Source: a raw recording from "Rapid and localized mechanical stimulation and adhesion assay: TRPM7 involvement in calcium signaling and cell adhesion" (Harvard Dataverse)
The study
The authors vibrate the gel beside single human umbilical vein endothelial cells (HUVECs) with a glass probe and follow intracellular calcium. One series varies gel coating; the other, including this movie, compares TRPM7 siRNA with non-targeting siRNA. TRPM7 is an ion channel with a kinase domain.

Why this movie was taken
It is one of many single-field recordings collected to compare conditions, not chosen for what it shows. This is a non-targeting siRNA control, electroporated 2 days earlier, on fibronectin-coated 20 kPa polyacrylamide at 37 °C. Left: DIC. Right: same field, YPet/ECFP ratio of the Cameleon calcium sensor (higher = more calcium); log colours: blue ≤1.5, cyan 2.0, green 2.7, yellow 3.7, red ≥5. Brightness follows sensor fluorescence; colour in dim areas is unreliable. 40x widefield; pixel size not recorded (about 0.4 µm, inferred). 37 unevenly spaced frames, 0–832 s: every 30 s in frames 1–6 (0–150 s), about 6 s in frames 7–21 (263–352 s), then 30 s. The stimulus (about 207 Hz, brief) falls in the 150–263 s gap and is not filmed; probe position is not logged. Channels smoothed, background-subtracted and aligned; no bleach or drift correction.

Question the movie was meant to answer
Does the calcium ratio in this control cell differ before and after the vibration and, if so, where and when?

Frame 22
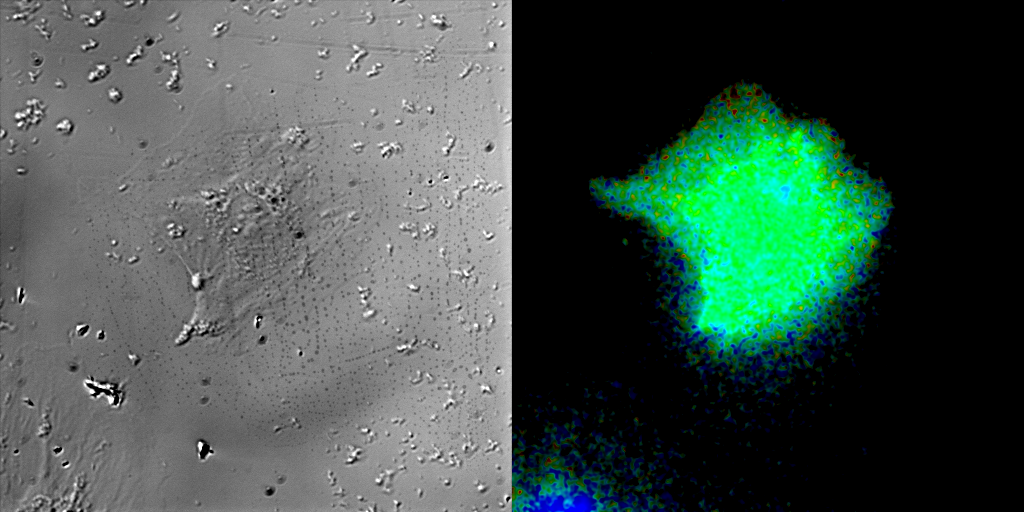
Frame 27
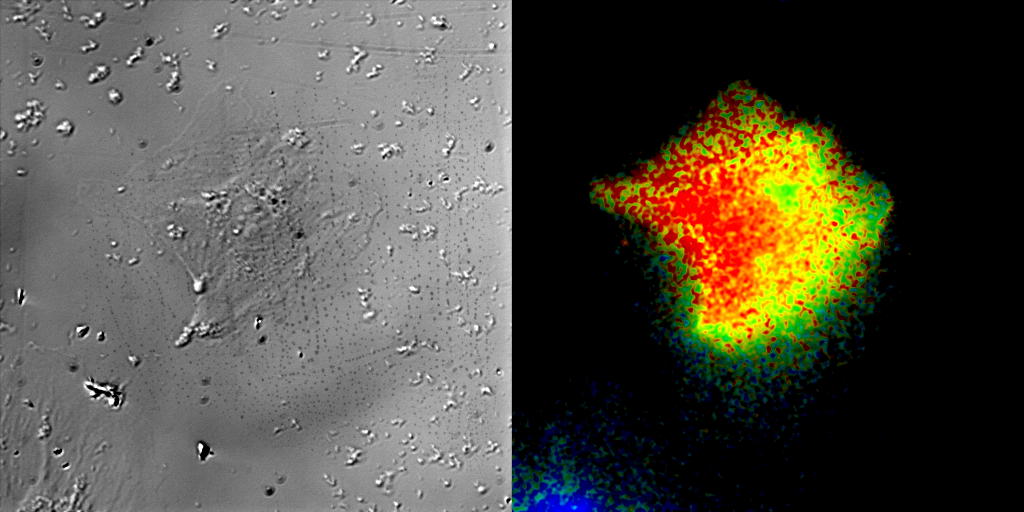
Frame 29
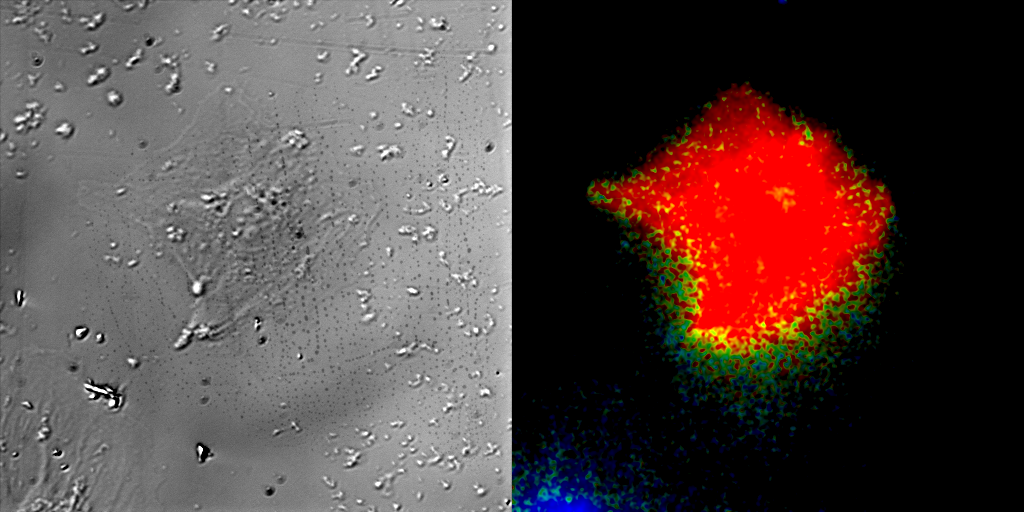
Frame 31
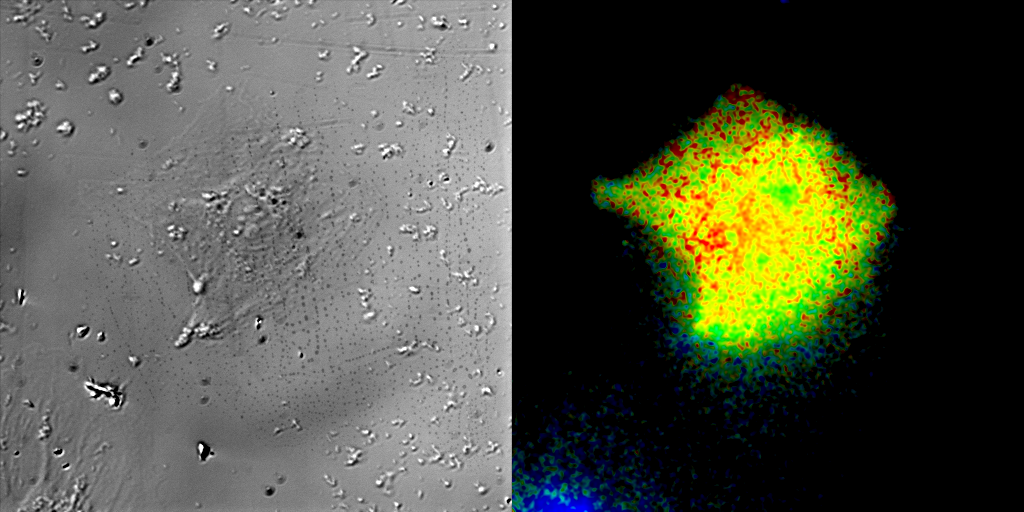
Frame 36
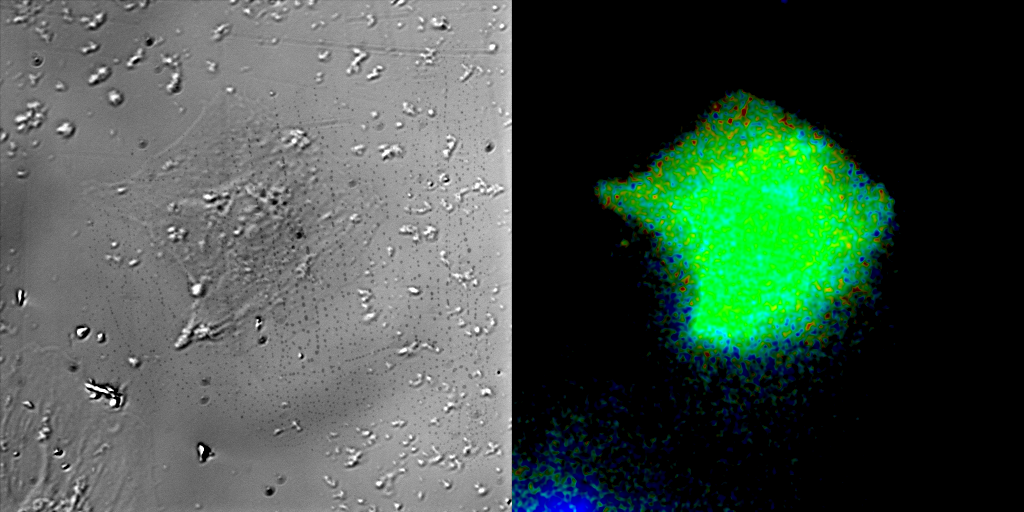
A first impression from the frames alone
Late, larger second calcium rise confined to one cell, about four minutes after filming resumed. Frames: after the first transient the body ratio falls to about 2.3 (frame 26, about 502 s by schedule). It jumps to about 3.7 to 5 in frame 27 and is clipped almost cell-wide in frames 28-29. The weak neighbour stays low. The second event is broader and longer than the first, and no local warming of the thick body is seen beforehand. Knowledge: refilled stores with IP3-driven release can give delayed spikes, and sustained entry can prolong them. Inference: vibration may leave the cell excitable for minutes. Spontaneous firing, light stress or a delayed mechanical trigger fit equally well, because the filmed baseline lasts only 150 s.

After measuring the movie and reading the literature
One control cell's second, longer calcium rise
In one of six filmed cells, about four minutes after imaging resumed following a brief vibration of the gel, calcium that had nearly returned to rest rose again for longer and was strongest on a different side; one case, without an unvibrated control, cannot show whether the vibration caused it.

One of six filmed cells shows a late second calcium rise; the other five, over six post-stimulus windows, do not. The test that would give it a cause, unvibrated cells under the same light, cannot be run here. The rise is therefore seen, and its cause and mechanism are untested.

In this control HUVEC the body ratio fell from 3.69 after the vibration to 2.31 (baseline 2.23), then reached 4.06 between 502 and 532 s, clipped across most of the body at 562-592 s and fell over the next four minutes without full recovery. It lasted above half-maximum about 126 s, against 17 s filmed for the first event, whose start was missed. It is larger for the whole cell, but at the first-hit corner both clip and cannot be ranked.

The two rises are strongest on different sides in their first filmed frames: bottom, then left. Bootstrap ranges do not overlap, and bright pixels alone give the same answer. Caution is needed: frames are 30 s apart, and a weaker leftward bias persists during the decay. No sector warmed beforehand.

Processing could have changed the amplitude, through clipping, smoothing, sequential exposures and background subtraction. It is unlikely to have made the event: the ratio nearly doubles in bright pixels, noise is independent between frames, and nothing shifts at onset. DIC sharpness dips only later, at the plateau. The dim neighbour falls, probably from over-subtraction, so it is a poor biological control. The right edge became more active in DIC shortly before, away from the strong side.

I favour an ordinary, separately started spike (about 0.50). Baselines total only about 840 s, where 0.3 events would be expected at the observed rate, so their silence decides nothing. One other cell crept up 4% before its stimulus, which slightly favours calcium moving without vibration. Priming by the vibration (0.20) and light stress (0.13) remain open. Light is poorly tested, since four of the five other cells had fewer exposures by that delay.

The nearest work opened is a late sustained elevation in HUVECs after strong one-minute shear (PMC7948745). This case differs in being a separate spike after near-recovery. Earlier work in this assay ties immediate whole-cell responses to entry and store release (PMC3203865). The source text read reports a transient only. Its score uses the maximum after stimulation with no time limit stated in the passages read, so late spikes could count; this is a caution, not a shown error. Counting late spikes across the archive is the next step.

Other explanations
1. Vibration primed this cell for minutes (residual IP3, entry, refilled stores), about 0.20. For: follows a stimulus, ratio still 4% raised. Against: 0 of 5 other cells; no time control. Not excluded.
2. Accumulated light stress, about 0.13. For: the event came after 26 exposures; by the same delay four of five other cells had only 20-25, so they test it weakly. Against: C14 had 43 and C7 32 in all without a late rise; no blebbing or rounding seen. Dose unknown.
3. ATP or contact from another, possibly unlabelled cell or debris, about 0.08. For: strong on the left. Against: left DIC quiet at onset; labelled neighbour did not rise, though it is a poor control.
4. Unlogged second mechanical disturbance, about 0.03. For: eleven recordings log several stimuli. Against: none logged here, regular 30 s frames, DIC shift only 0.2 px at 26-27.
5. Optical or processing artefact, about 0.02. Colour clipping hides the peak; sequential exposures, smoothing and background subtraction may change amplitude. They cannot easily double the ratio in bright pixels, make a left-right gradient also present in bright pixels only, and decay over eight frames. Repeated frames excluded (noise correlation -0.03 to 0.09).

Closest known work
NEAREST: PMC7948745 (opened in passages), HUVEC under shear: a Piezo1-dependent first rise, then a TRPV4-dependent sustained elevation measured at 8 min. Same: HUVEC, mechanical stimulus, late calcium. Differs: plateau rather than separate spike after near-recovery; needs 1 min of strong force, 5 s gave none. It also states that calcium oscillations occur in endothelial cells under physiological conditions. Left as new: a separate late spike with a different strong side in this assay, one cell.
PMC3203865 (opened in passages): same group, HUVEC, similar vibration at about 140 Hz; immediate global response needs entry, PLC and ER release; no delayed second spike found in passages read.
PMC4203723 (opened in passages): stretch starts oscillations in human mesenchymal stem cells; spontaneous ones common. Different cell, prolonged stretch.
PMC2917103 (opened in passages): random spike nucleation in astrocytes and models; not mechanical.
PMC4337650 (opened in passages): force-induced ER release in stem cells.
PMC7506572 (opened in passages): nothing relevant found.
PMC4422584 (opened): the source.

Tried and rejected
Repeated frames and a focus or drift jump at onset (rejected). Field-wide ratio rise (neighbour falls). Warming before onset (not seen). Same corner re-igniting (sides differ, bootstrap ranges apart). 'Larger' at the first-hit corner (undecidable). Disturbance at the left in DIC (not seen; right-edge activity is). My earlier statements that no DIC change occurred, that all baselines were flat and that five movies tested light dose equally were too strong and are corrected. Neighbour as clean control (rejected). First regional script failed, rerun as a check. Searches for a spontaneous spike rate in HUVEC gave no number.

